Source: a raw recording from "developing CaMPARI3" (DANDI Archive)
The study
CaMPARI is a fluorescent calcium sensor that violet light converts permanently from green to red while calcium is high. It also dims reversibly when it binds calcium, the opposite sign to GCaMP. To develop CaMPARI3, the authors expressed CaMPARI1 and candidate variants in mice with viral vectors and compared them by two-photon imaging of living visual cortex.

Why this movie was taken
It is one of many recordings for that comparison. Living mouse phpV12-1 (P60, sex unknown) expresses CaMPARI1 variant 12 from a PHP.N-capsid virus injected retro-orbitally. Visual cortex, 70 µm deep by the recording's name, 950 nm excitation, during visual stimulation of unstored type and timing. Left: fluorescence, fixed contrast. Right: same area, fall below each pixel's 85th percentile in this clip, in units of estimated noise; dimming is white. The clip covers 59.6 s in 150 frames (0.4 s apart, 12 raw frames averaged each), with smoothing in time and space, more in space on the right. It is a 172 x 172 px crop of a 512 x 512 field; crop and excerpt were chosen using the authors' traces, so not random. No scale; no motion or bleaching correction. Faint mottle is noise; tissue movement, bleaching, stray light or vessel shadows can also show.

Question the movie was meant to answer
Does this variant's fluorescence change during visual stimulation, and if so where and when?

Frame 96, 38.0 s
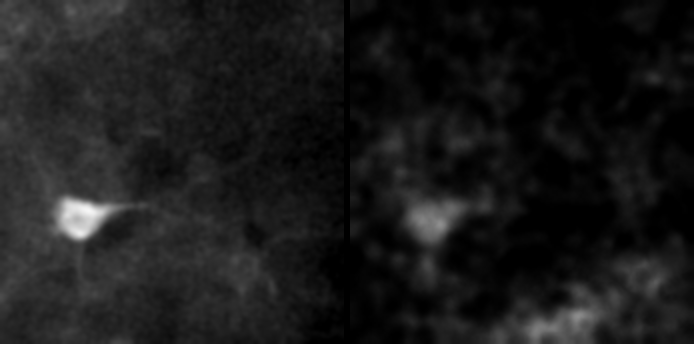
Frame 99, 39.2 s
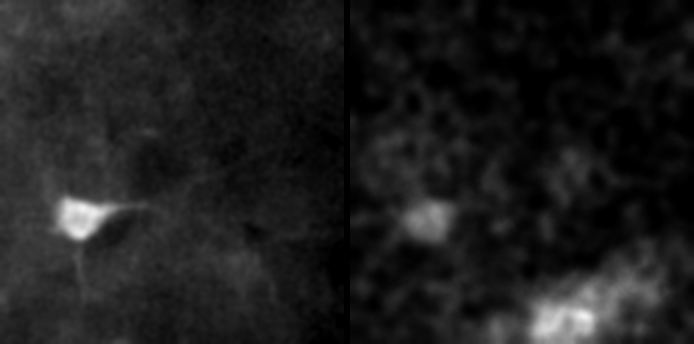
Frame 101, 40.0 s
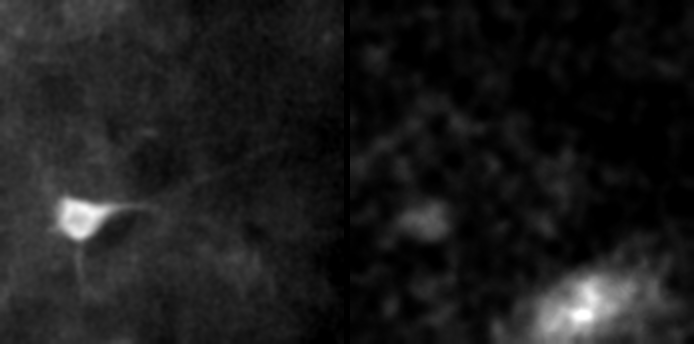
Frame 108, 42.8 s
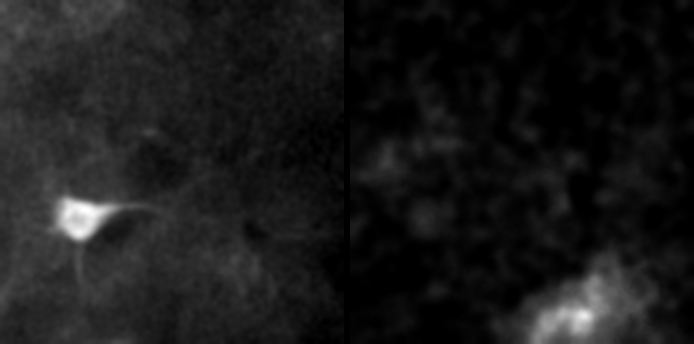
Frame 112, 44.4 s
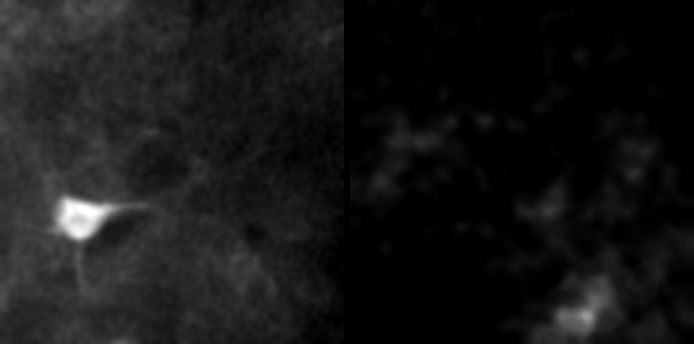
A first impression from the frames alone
A straight-edged band of dimming is renewed on the soma's rhythm but builds up without full recovery, like accumulating blood-vessel dilation. Seen: from 37.2 s the region dims, partly recovers by 44.4 s, dims again from about 45.2 s, partly recovers by about 52.4 s, and dims again from about 53.2 s to its deepest near 57 to 58 s. Renewals follow the somatic rhythm, yet recovery takes seconds longer than in the soma. The same oblique orientation and edge toward the cell return at 38.8, 46.0 to 47.6 and 54.4 to 56.0 s. Established: vessel dilation can alter two-photon brightness in mouse cortex even for calcium-insensitive GFP. Inference: slow clearance, build-up and a recurring straight edge suit an overlying vessel dilating with each cycle, so the strongest signal in the map may be haemodynamic. A dimming sensor has the same sign as this artefact, which matters for ranking variants. Against it: the band becomes rounded at 48.8 to 49.2 s and loses its straight edge late, and neurites there change focus.

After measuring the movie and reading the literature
Sharp-edged patch dims; surface vessel shadow unlikely
A patch of brain tissue with one straight edge dims nearly in step with a nearby neuron and stays dimmer after 40 s; its edge looks too sharp for the shadow of a surface blood vessel, but this one recording cannot show whether local nerve activity or a vessel close to the focus causes it.

The deciding test, a calcium-insensitive label or a vessel image, cannot be run on this file, so the cause is untested. What is seen is one patch, in one clip of one mouse, and in 0 of 5 other movies (12).

Near the lower right, tissue containing a dim cell and fine processes loses up to 13% of its raw brightness while the rest of the field loses about 3% (1, 9). The change is local: the field shifts by at most 0.2 px and registration leaves it intact (9). From 38 s its border is sharp in 15 of 17 windows, but wanders by about 10 px; only 2 of 4 earlier dips share such a border (33). The first reader's description needs two corrections: the region already dips at 4.8, 16 and 25.6 s, and 'build-up' is mainly a single step at 37-40 s followed by a modulated plateau (9).

Is it an overhead vessel? Several measurements allow it. Bright structures and their surroundings fade together (fine contrast falls to 0.71-0.76; 16, 22). The patch lags other neuropil slightly in 5 of 5 events (33), recovers slowly (9), and runs into a corner that is dark at baseline and could be a vessel's footprint (32). Others oppose a surface vessel. A simulated shadow from 70 µm above has an edge of about 50-110 px, against roughly 15-17 px measured; only something about 5-15 µm above the focus fits, with scale and aperture borrowed from companion papers (27). The core of the patch is not darker than its flank at baseline (32). Slope lags are 0.05-0.31 s behind other neuropil, and by time to 25% of the fall the patch is within 0.9 s of the soma in 4 of 5 events, though one was 1.7 s late (27, 33). Its parts trade places between events (32).

I lean to a local calcium rise in labelled processes (about 45%). A vessel near the focus (about 25%), a surface vessel (5%), tissue movement (12%) and an astrocyte territory (10%) remain. Against my own reading: neuropil in V1 is reported coherent over at least 200 µm (31), no single process was resolved, the 8 s rhythm explains only 16% of the variance (22), and at 32.8 s the soma dips most while the patch hardly changes (9).

The nearest paper opened shows that GFP itself dims in mouse V1 with gratings and varies inversely with vessel size (17), so the reader's general caution stands for a dimming sensor; this clip does not demonstrate it. What is left as new is a sharp border and a held plateau in one selected, cropped patch. No source paper was found (3, 15, 19, 28).

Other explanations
1. Dilating vessel above the plane (about 30%; pial vessel at 70 µm about 5%, vessel close above the focus about 25%). FOR: near-uniform gain loss (fine contrast tracks mean brightness, r = 0.91; 16); the band lags the neuropil slightly in 5 of 5 events (33); recovery is slow (9); the patch continues into a corner that is dark at baseline (602 falling to 519), which could be a vessel's footprint (32); GFP dims with gratings in V1 (17). AGAINST: simulated shadow edges on these frames are 113 px wide at 70 µm height (NA 0.8, 0.586 µm/px) and 51 px (NA 0.5), against about 15-17 px; only about 5-15 µm above focus fits (27; scale and NA borrowed from companion papers; the simulated shape is one bar). Where the drop is steepest and deepest, baseline is as bright as its flank or brighter (661-684 vs 604-662; 32). Lags are under 1 s in 4 of 5 events by the 25% time. A visible dark spot beside the band does not widen (106.2 vs 106.5 px), though noise of 22 px would hide small changes and it is not proven to be a vessel (22).
2. Local focus or tissue movement (about 12%). FOR: neurites change appearance (21); vertical shift in the lower right correlates with the band (r = -0.76; 16). AGAINST: the early-late shift is 0.14 px, and pattern correlation with baseline (0.91-0.94) is like the mid-field control (0.89-0.95; 22).
3. Astrocyte territory (about 10%). FOR: bounded domain, long plateau. AGAINST: near-synchronous onset; cell type unknown.
4. Bleaching or display (under 3%): partial recoveries, and the change is in the left panel.

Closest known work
NEAREST: PMC12119086 (opened: 17, 23, 29). Two-photon GFP fluorescence in mouse V1 falls with gratings and varies inversely with vessel cross-section. Same: local, heterogeneous, stimulus-linked dimming as a confound. Differs: calcium-insensitive fluorophore, cells and population averages; a straight-edged patch is not described in the passages read. It cites Shen et al. 2012 for occlusion under arterioles (not opened).
PMC5519560 (opened: 31): visually driven neuropil calcium in V1, reliable in patches, coherent over at least 200 µm. Differs: slow fall-off with distance, no sharp border.
PMC9871923 (opened: 18, 24): CaMPARI1 dims in V1 somata during gratings. Differs: neuropil not analysed in the passages read.
PMC6202339 (opened: 13): CaMPARI1 unbinds calcium slowly, a possible cause of slow recovery.
PMC4632942 (abstract only: 20, 26): astrocyte microdomains in V1.
LEFT AS NEW: only the sharp border and the held plateau, in one patch.

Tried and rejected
Zero level: 181 raw units from the variance-mean relation (11), 407 from fine-contrast scaling (16). The offset-corrected fall depends on it (0.13 to 0.38 in the core for 0 to 440; 33), so only raw falls are claimed. A check bootstrap intervals are for retained gain, not loss. Amplitude ratios in very short recovery epochs (22) are inflated by noise shared between frames (controls reach 1.11). A leaky integrator of the soma (16) chose the shortest time constant and leaned on the linear trend, so it does not explain the step. Growth of the dark right corner (22) follows from a fixed threshold on dimming pixels. My first reading, that the edge stays within 2.3 px, held only for four averaged windows (16); finer windows wander by 10 px (33). My first reading, that the whole band is as bright as its flank at baseline, holds for the core only (32). 
RAW-DATA HANDLING: 12-frame averaging and 0.4 s smoothing limit lags to about a frame; they could not create the band or its edge, which are measured from the left panel (1 px smoothing). The per-pixel 85th percentile affects only the right panel. Excerpt and crop were chosen for a local dip, and the crop cuts the patch off, so its full shape is unknown.

